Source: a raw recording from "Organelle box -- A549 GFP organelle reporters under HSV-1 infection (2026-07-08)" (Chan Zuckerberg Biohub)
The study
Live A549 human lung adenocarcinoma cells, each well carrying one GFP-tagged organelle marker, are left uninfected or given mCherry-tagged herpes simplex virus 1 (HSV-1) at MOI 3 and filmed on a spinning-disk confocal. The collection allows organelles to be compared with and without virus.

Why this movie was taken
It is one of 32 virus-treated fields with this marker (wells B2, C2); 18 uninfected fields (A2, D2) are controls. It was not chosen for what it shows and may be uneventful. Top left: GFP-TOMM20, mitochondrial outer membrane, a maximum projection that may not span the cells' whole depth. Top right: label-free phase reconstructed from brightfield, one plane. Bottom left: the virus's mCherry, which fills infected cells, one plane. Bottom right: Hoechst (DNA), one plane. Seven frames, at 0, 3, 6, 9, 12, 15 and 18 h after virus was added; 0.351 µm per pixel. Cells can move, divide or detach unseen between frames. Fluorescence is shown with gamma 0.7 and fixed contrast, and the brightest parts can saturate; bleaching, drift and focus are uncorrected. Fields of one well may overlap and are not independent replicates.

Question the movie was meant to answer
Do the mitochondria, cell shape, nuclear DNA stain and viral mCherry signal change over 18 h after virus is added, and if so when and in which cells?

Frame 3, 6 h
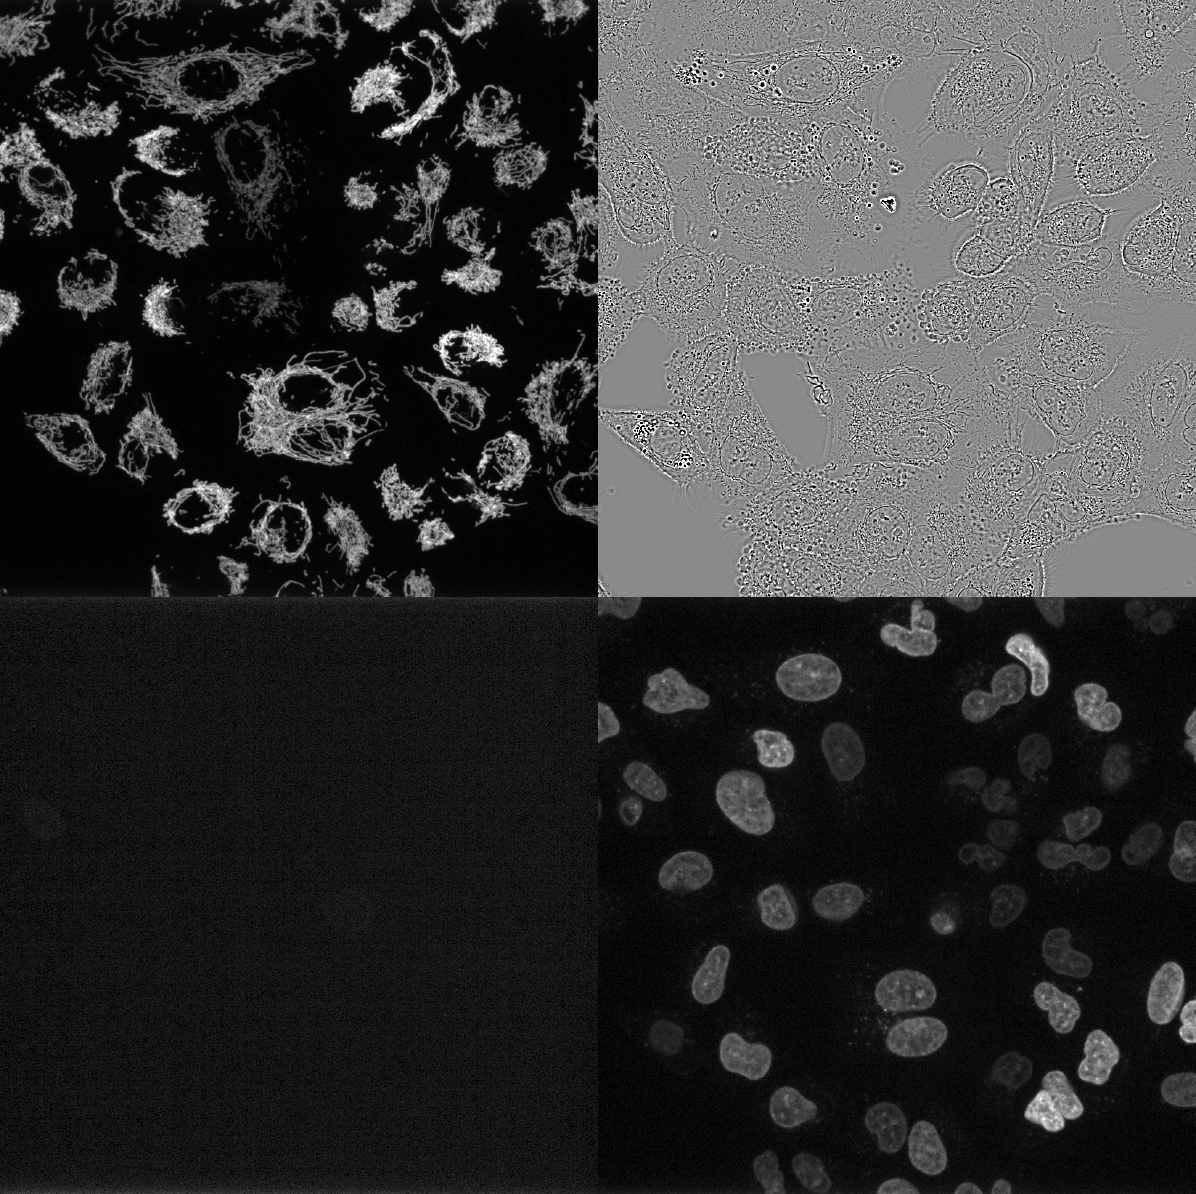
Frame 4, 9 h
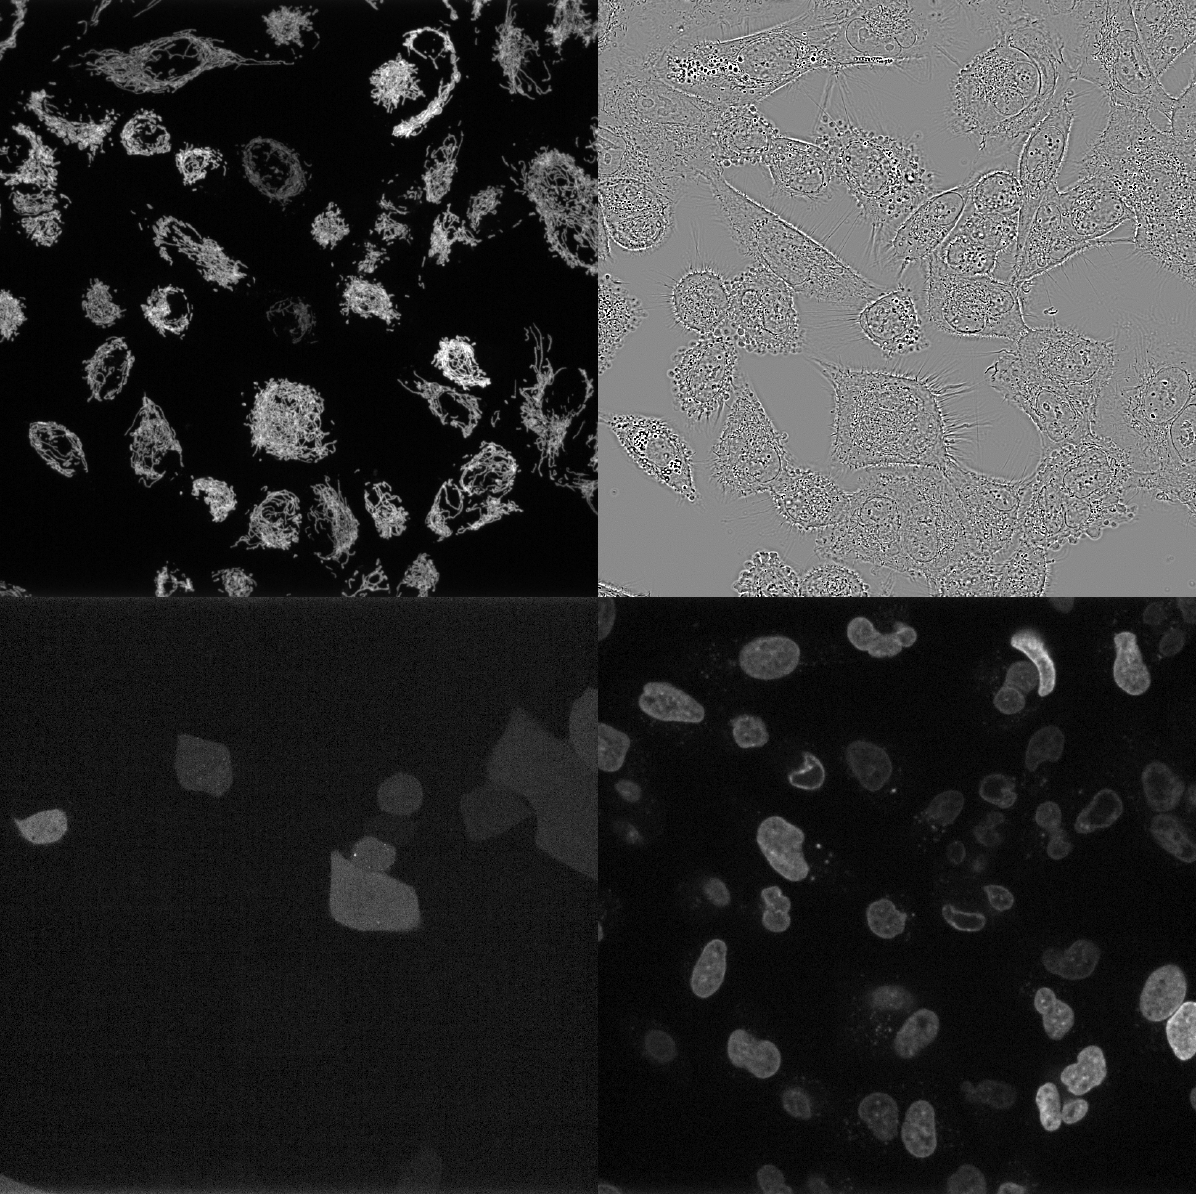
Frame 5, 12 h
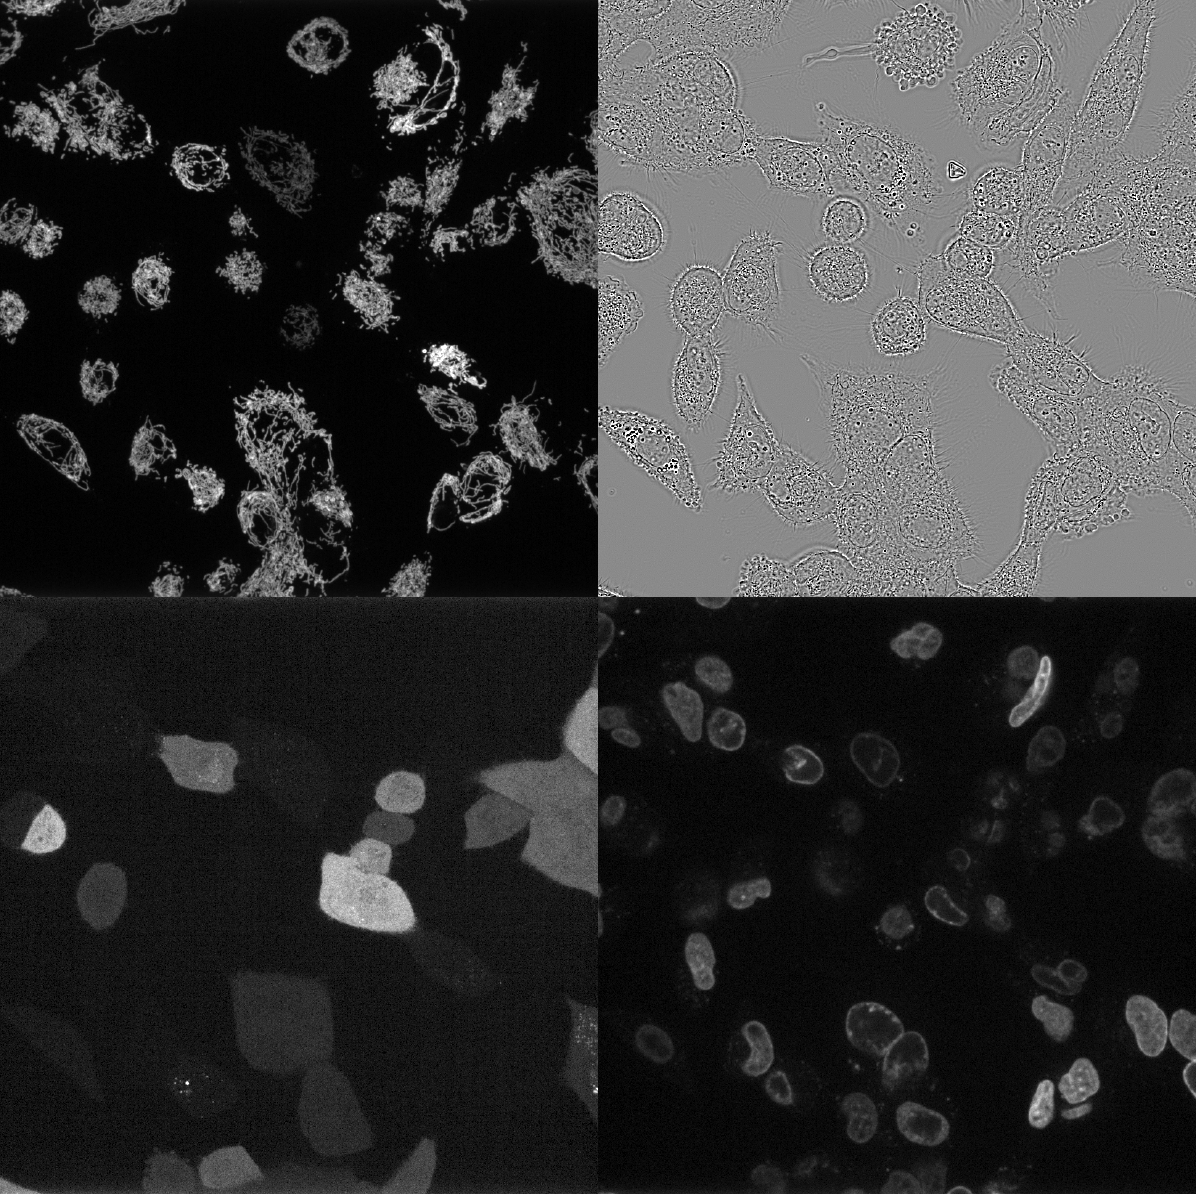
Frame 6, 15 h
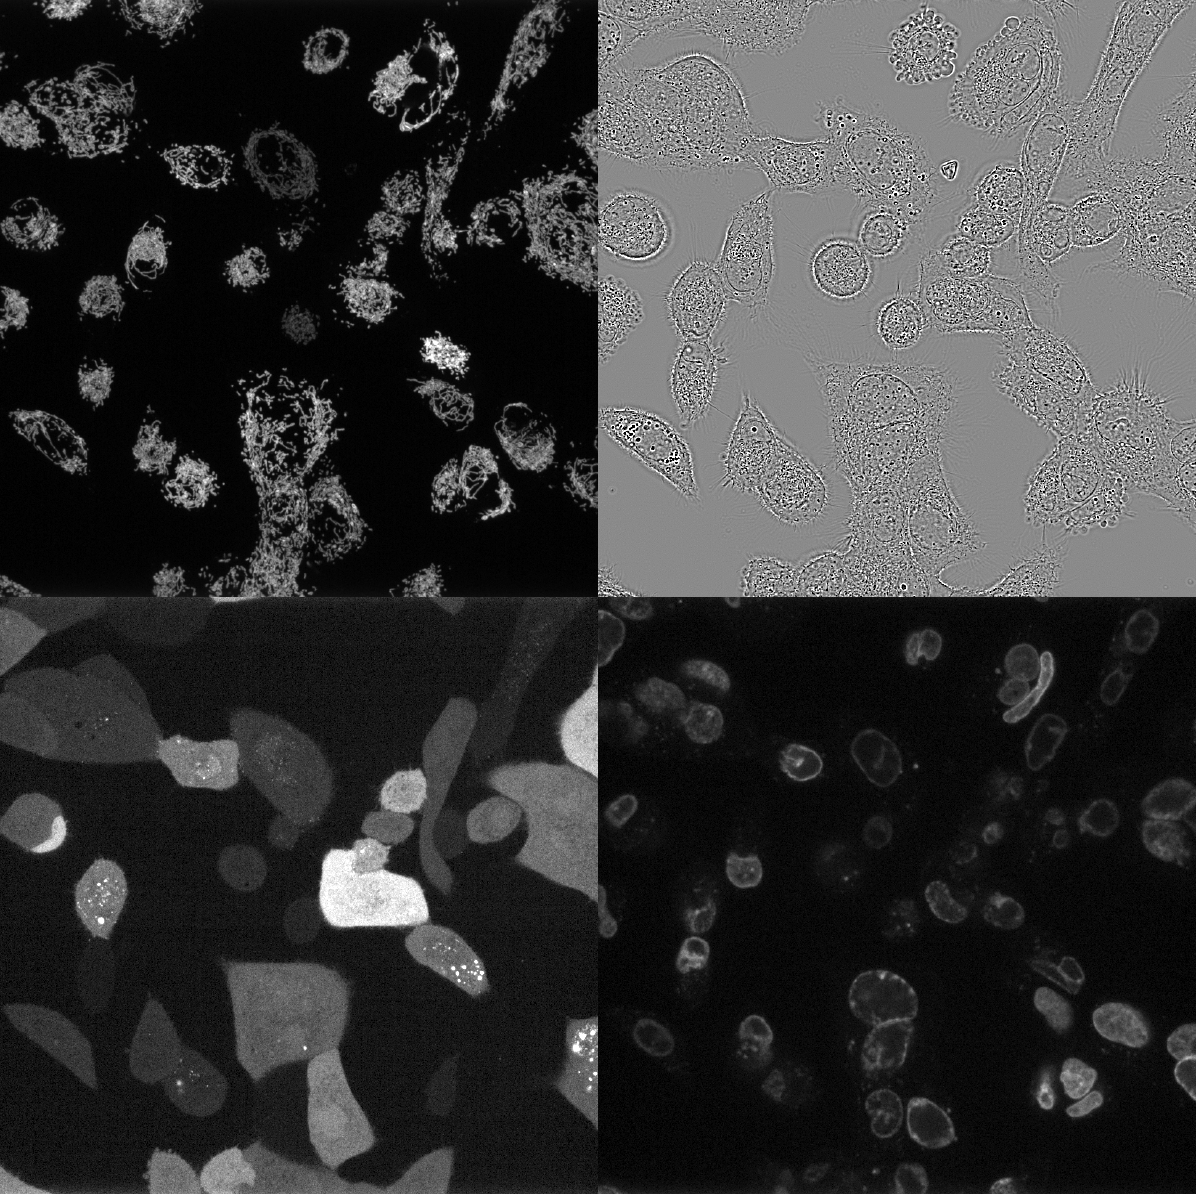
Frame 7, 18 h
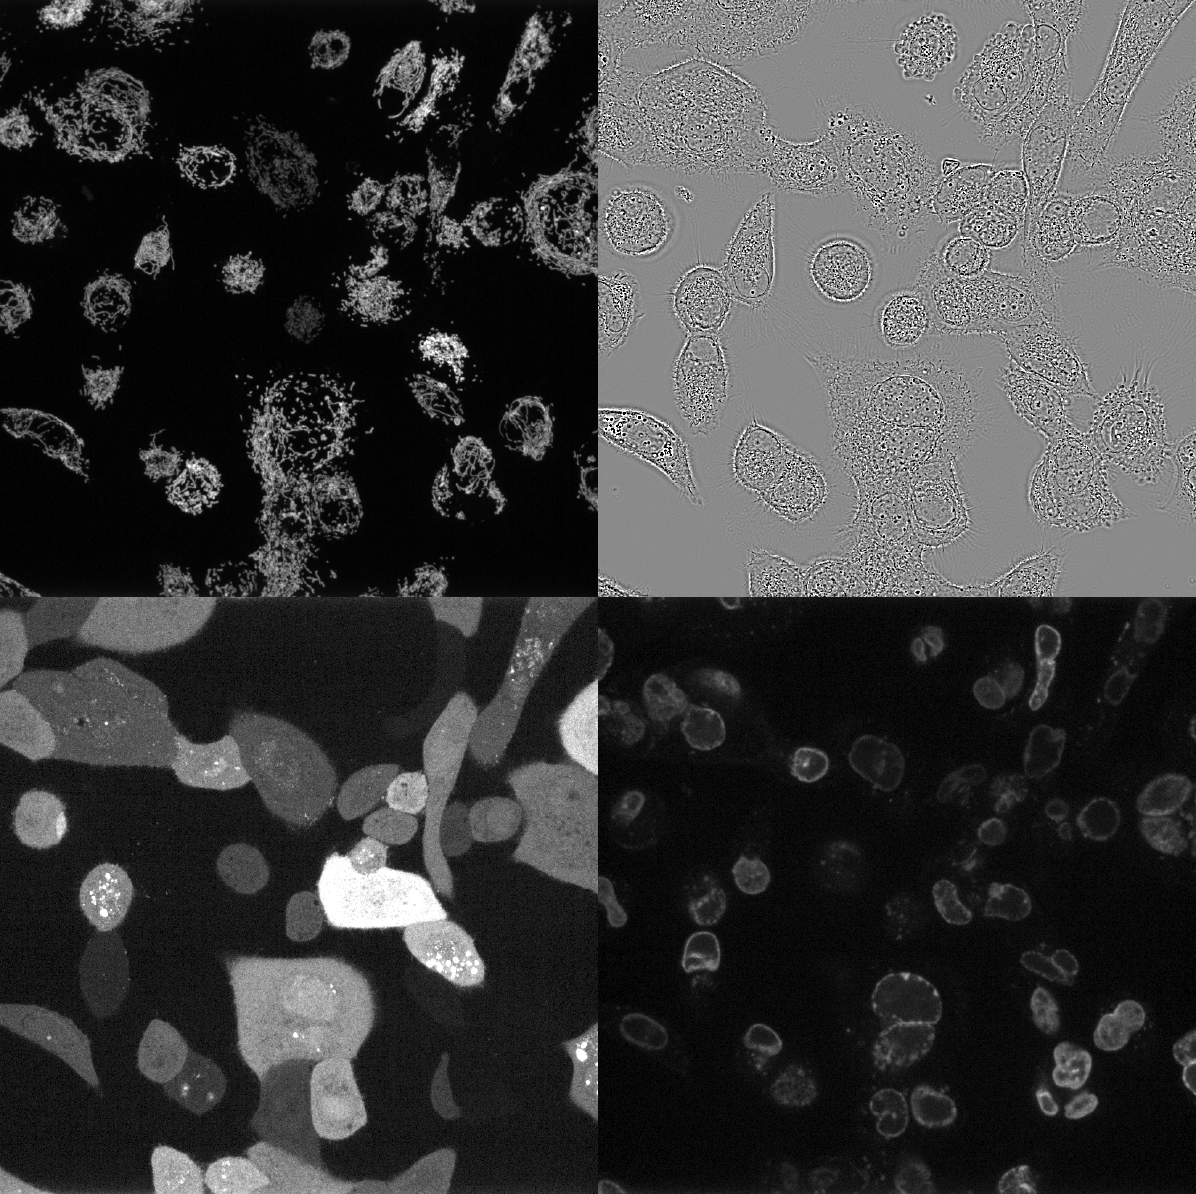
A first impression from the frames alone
MCherry puncta are most prominent in late, dim expressers, which raises the possibility of uptake from neighbours. Seen: the lower right-edge cell carries puncta at 12 h while its diffuse mCherry is weak. The cell touching the brightest cell is barely visible at 12 h, has bright puncta at 15 h and larger ones at 18 h. The upper-right spindle cell follows the same course. Large early expressers such as the right-edge cell stay mostly smooth, although saturation could hide puncta in the brightest cell. Known: mCherry survives acid and proteases and persists in lysosomes. Inference: if lysosomes only collected a cell's own reporter, the early, bright cells should have the most puncta. The reverse pattern suggests that some late cells take up mCherry-bearing fragments, vesicles or virus clusters before or during their own expression. Stronger autophagy in late cells is an alternative.

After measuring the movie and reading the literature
Red dots in infected cells ignore bright neighbours
In a minority of herpes-infected lung cells (19 of 123 at 18 h) the virus's red reporter gathers into bright dots, and these are no commoner in dim, late cells or beside bright neighbours, so a cell storing its own reporter is a simpler but untested explanation than uptake.

Not possible with these data, and stated first: no lysosome or autophagy marker was imaged, and no cells unable to express viral genes were present, so neither self-storage nor uptake was tested directly.

The first reader saw bright mCherry puncta in four cells and proposed that late, dim cells take up mCherry from neighbours. The puncta are real. Similar cells occur in all three other infected fields opened, and none of 14 frames from two uninfected fields has such a spot. They are a minority feature: 7/77, 11/111 and 19/123 unsaturated cell objects at 12, 15 and 18 h.

The claimed pattern does not hold. Puncta number is unrelated to diffuse brightness. A weak negative trend per area at 18 h (rho -0.19) is in the reader's direction, but modest test spots were found in nearly all dim cells and in 1 of 57 bright ones, so bright cells hide puncta. Counting only spots bright enough to be visible throughout, the dimmest quarter has the fewest, 0/22 and 1/23.

Newly expressing cells are not enriched either: 3/33 v 4/44 older cells at 12 h, 1/34 v 10/77 at 15 h and 1/15 v 18/108 at 18 h. A deficit is suggested later but is absent at 12 h, so I do not claim that puncta need time after onset.

Neighbours did not matter measurably. With a bright neighbour one frame earlier, 0/11, 5/62 and 13/89 cells were punctate, against 7/66, 6/49 and 6/34 without. Samples are small and fields of one well are not independent.

In eight punctate cells measured by hand, puncta never preceded diffuse signal: three had diffuse signal first, two went from weak signal with faint spots to strong puncta, and three gained both between frames. Three-hour sampling limits this.

The best explanation, inferred, is that some cells store their own reporter in lysosome-like vesicles. Red fluorescent proteins resist lysosomal breakdown, and mCherry alone forms LC3-positive puncta in HeLa and HepG2. Viral bodies or aggregates remain possible because the construct is not described. Hoechst and phase do not identify the spots.

Uptake is not excluded. Two very dim cells have spots far brighter than their cytoplasm, debris appears in one field at 18 h, and vesicles from HSV-1-infected cells can carry infection. mCherry is one plane, so projection did not create the spots, though focus could hide some.

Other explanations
1. Uptake from neighbours or medium (about 10% as main cause). For: main-field dim cell at 12 h (diffuse 0.016, spot 0.68) and C2_11 dim cell (0.0115/0.14 at 12 h, 0.048/0.84 at 15 h); 23 peaks outside expressing cells in B2_15 at 18 h, so debris exists. Against: cells with a bright (>0.1) neighbour in the preceding frame v others: 12 h 0/11 v 7/66, 15 h 5/62 v 6/49, 18 h 13/89 v 6/34 (all P>0.5, odds ratios 0-0.8; the measure did flag the known touching cell, 0.27-0.30). Same-frame contact with a cell >0.3: 4/41 v 7/70 and 10/58 v 9/65 (P=1, 0.63). Touching any expresser at 18 h was 18/107 v 1/16 (P=0.46), too few untouched cells to judge. Counts are small, so a modest effect is not excluded.
2. Viral assemblies, replication-linked bodies or aggregates of mCherry (about 17%). The construct is unknown. Not separable here.
3. Detection bias: acts on the pattern, not the spots; spike-ins show modest puncta are hidden in bright cells.
4. Autofluorescence or hot pixels (<2%): zero spots in two uninfected fields.
5. Single-plane focus: may explain puncta lost by 18 h in the B2_7 and B2_15 cells; not testable.

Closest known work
Nearest: PMC13399571 (opened, passages): plain mCherry in HeLa and HepG2 forms puncta colocalising with LC3B. Same: mCherry expressed in the cell forming puncta. Differs: plasmid, no virus, no timing from onset. Left as new: only counts of such puncta in HSV-1-infected A549 cells and the absence of a contact effect.
PMC9385206 (opened, passages): red fluorescent protein resists proteolysis and accumulates in lysosomes in basal conditions, citing Katayama 2008, not opened. Differs: LC3-fusion, no infection.
PMC3931630 (opened, passages): mRFP and mCherry stay fluorescent in lysosomes. Differs: no infection.
PMC5671993 (opened, passages): HSV-1 with mCherry-NLS, onset varying by more than 3 h between cells; passages returned do not describe cytoplasmic puncta.
PMC5923088 (opened, passages): microvesicles from HSV-1-infected HOG cells infect CHO cells; dyed microvesicles (from uninfected cells) are taken into HOG cells. Transfer is possible, but reporter puncta in late expressers are not shown.
Search results only, not opened: PMC9655901, PMC4929686 (HSV-1 and autophagy).

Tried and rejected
Checks failed on an array-shape error and were redone. My own first claim, that puncta are nearly absent in newly expressing cells, failed when 12 h was added (3/33 v 4/44) and was dropped; using >=2, >=4 or >=6 puncta gave the same mixed picture. I also dropped the spindle cell as a clear diffuse-first case: faint spots appear with its first diffuse signal. Raw maximum excess rises with diffuse signal (rho 0.58-0.72), probably shot noise and edges, so it was not used. GFP was lower at puncta (38% above control, P=0.009), so they are not obviously mitochondrial. Pooled puncta and repeated cells are not independent, so P values are indicative. Processing: mCherry is one plane, so no projection made the spots; gamma and fixed contrast were undone, but saturation, size reduction and compression can hide or merge spots, and 3 h sampling can hide order.

